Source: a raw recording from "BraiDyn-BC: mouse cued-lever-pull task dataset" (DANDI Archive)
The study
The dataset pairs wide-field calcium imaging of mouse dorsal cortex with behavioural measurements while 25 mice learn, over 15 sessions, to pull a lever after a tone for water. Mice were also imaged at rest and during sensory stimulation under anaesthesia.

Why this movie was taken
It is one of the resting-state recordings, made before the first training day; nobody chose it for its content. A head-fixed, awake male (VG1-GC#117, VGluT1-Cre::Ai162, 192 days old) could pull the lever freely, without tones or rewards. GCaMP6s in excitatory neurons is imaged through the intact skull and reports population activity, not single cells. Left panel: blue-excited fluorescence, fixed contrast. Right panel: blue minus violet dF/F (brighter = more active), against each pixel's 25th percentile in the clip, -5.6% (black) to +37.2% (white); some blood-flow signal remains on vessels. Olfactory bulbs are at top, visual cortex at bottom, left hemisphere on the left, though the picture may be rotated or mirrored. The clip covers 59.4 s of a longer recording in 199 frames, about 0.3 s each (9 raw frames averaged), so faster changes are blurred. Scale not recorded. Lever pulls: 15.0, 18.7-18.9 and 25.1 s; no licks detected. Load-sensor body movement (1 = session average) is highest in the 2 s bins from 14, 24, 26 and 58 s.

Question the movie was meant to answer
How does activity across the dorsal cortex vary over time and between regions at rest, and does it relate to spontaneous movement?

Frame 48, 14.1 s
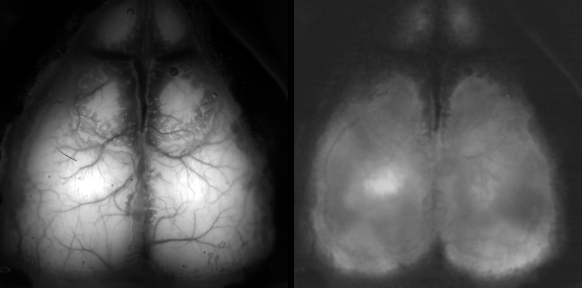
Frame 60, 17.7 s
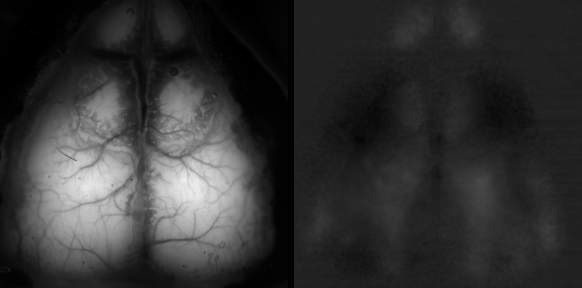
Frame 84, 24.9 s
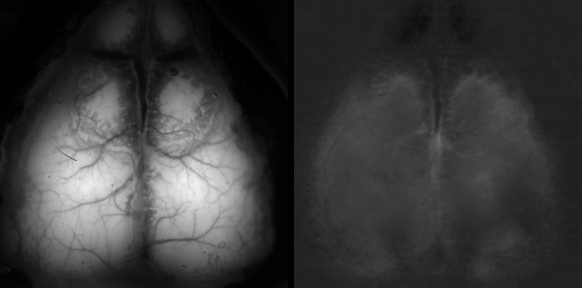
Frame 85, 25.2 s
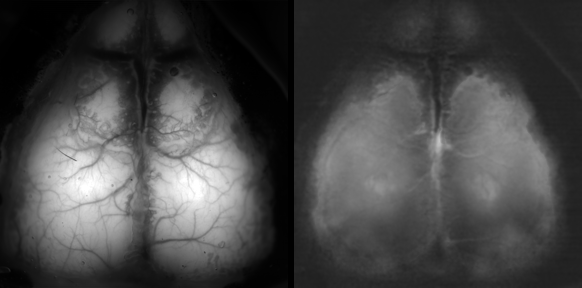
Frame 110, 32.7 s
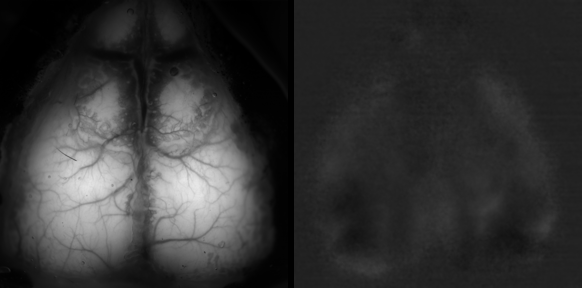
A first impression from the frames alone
A weak frontal-lateral event often precedes a near-cortex-wide activation by about 2 s. Seen: weak or partial frontal-lateral activity at 11.4, 31.5, 42.3 and 54.6 s is followed by broad activation at 13.5, 33.6, 44.7 and 56.7 s, a gap of 2.1-2.4 s each time. A faint frontal-lateral trace at 23.7 s precedes the 25.2 s activation by 1.5 s. The notes treat these as separate recurring patterns, not as an ordered pair. Counterexamples: 7.5 s follows a broad wave and is followed by a low state, 20.1 s has no broad successor for about 5 s, and 48.0 s follows only a brief frontal rebound. Inference: the first event could be a facial or whisker movement or a small arousal pulse that primes a global one, or both could ride on a slow arousal or breathing rhythm. With so few events, chance is possible.

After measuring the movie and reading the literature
Frontal flicker before cortex-wide surge: probably coincidence
In one minute of a resting mouse's brain activity, four of nine weak frontal pulses came about two seconds before one of eight large cortex-wide surges, but five other clips did not show this gap more often than chance (4 of 24 pulses, about 3 expected).

The decisive tests could not be run: the full 10-minute recording and the face and pupil videos were not available here, so cause is untested. What follows rests on one minute of one mouse and five other clips.

The question is whether a weak activation of frontal and lateral cortex announces, about two seconds ahead, a near-global activation of dorsal cortex at rest.

Both kinds of activity are seen. Eight broad activations cross a 60%-of-cortex criterion. The supposed precursors are not one thing. At 42.3-42.9 s there is a clean bilateral frontal-lateral pulse, then about a second of quiet, then the 44.7 s surge. At 54.6 s the cortex is on a plateau that never switches off before 56.7 s. At 31.5 s it is the last bump of a plateau that also includes visual cortex. At 11.4 s it is a roughly 3% elevation, and at 23.7 s essentially nothing. One of five is a discrete pulse followed by a gap.

When events are picked by rule, the answer depends on the rule. Frontal-minus-posterior peaks precede broad onsets no more than chance (3 of 12, p=0.30). Frontal-lateral pulses matched to posterior onsets do cluster: four of nine are followed at exactly 2.1 s, p=0.03 after allowing any lag, before four of the eight broad events. The uncorrected blue panel gives 4 of 10, so the blood-flow correction did not create this, and averaging to 0.3 s cannot create a 2.1 s gap. But this is the data that suggested the idea.

The other movies are the fair test. In five clips, 4 of 24 pulses were followed at 2.1-2.4 s against 3.1 expected, and 9 of 24 at 1.5-2.4 s against 6.7 (p=0.38 and 0.20). The second number leans the claimed way. The same test found bumps planted before only 30% of onsets in at least 93% of runs, so a strong general dependence would have been seen. Frontal-lateral balance also does not help forecast posterior activity in the main movie (p=0.50).

The simplest account is that two frequent patterns of awake cortex fall about two seconds apart several times in one minute, helped by choosing frames. That they reflect movement or arousal is inferred. A genuine lead would not be strange: motor cortex activates about 2 s before isolated limb movements in mice (PMC9671502), and whisker movement precedes walking by seconds (PMC10238096). The passages of the data paper that I read describe no such sequence. A dependence confined to this mouse at rest remains possible.

By-product: the registered image shifts by up to 0.18 px with front-back activity balance in all six movies; it should not be read as movement without checking.

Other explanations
1. Pre-movement ramp: frontal-lateral cortex engaged 1-2 s before a spontaneous movement that drives the broad event (about 15%). For: published approximately 2 s motor-cortex lead before isolated limb movements (PMC9671502); load-sensor rises at or near the 13.5, 25.2 and 56.7 s events. Against: load-sensor values 0.1-0.5 around 33.6 and 44.7 s; no excess in held-out clips.

2. Face movement or small arousal pulse priming a larger one (about 10%). For: whisker movement precedes walking by several seconds (PMC10238096). Against: same statistics; face and pupil untested.

3. Shared slow arousal or breathing rhythm with fixed lag (about 4%). Against: broad intervals irregular, 3.3-11.1 s; no strong FL autocorrelation peak in main. Respiration cannot be tested at 0.3 s.

4. Processing artefact (about 1%). The 9-frame averaging blurs timing to 0.3 s, so sub-frame order is lost, but cannot create a 2.1 s gap; the fixed per-pixel baseline cannot reorder events; violet subtraction is excluded by the blue-only panel; displacement is at most 0.18 px and near zero at 11.4 and 31.5 s. Excerpting matters differently: one minute gives only 9 pulses.

A separate effect, not a 2 s precursor: in the three task movies 14/28 FL peaks fall 0.3-0.9 s before broad onset (null 5.3). Detector A's cut-off at threshold crossing inflates this; half-rise leads are 0.05-0.13 s in task clips and about 0 in main, and detector B shows no 0.6-1.2 s excess.

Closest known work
PMC9671502 (Mitelut et al. 2022, eLife; opened, passages) is the nearest: wide-field calcium in mice; motor cortex activates about 2 s before isolated left-limb movements, and actions are decodable seconds ahead. Same: multi-second motor-cortical lead, similar lag. Differs: aligned to tracked movements in a water-rewarded self-initiated pull task over many trials, not a lag from a frontal-lateral event to a global cortical event. What would be left as new is that event-to-event lag at rest, which the held-out clips do not support.

PMC10238096 (opened, passages): cholinergic and noradrenergic axons; whisker movement precedes walking by several seconds. Same: staged facial-then-body sequence. Differs: axons, not excitatory wide-field.

PMC12871110 (opened, passages): wide-field motifs and activity in the second before spontaneous forepaw movement. Differs: about 1 s; no ordered motif pair in passages read.

PMC11136495 (opened, passages): twitch, whisk and walk aligned to pan-cortical two-photon activity. Differs: no such lag seen.

PMC13326863 (not opened; abstract): whisking with subtle body twitches followed by pupil dilation; auditory cortex.

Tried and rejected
- Image displacement as a movement proxy. It correlates with FL-minus-POST in all six movies (r -0.74 to -0.89), and painting the dF/F pattern on a still image does not reproduce it, so it is present in the registered frames. Because its sign follows front-back brightness balance more than FL itself, brightness-biased motion correction is one possible source (inference, untested); not used as evidence of movement.
- 0.3-0.9 s lead in task movies: partly made by detector masking.
- Predictive (Granger-type) test: p=0.01 in other6 only, 1 of 6 movies, no 2 s pattern in its lag coefficients.
- FL level before broad onsets: low rather than high in raw FL (main p(high)=0.95), because onsets follow quiet periods; FL-minus-POST is significantly low beforehand in other5 and other6 (p(high) 0.97 and 1.00).
- First sensitivity control used detector A only: planted before all onsets p=0.015-0.03 in three movies; before half, p=0.03, 0.035 and 0.20. Replaced by a detector-B pooled control.

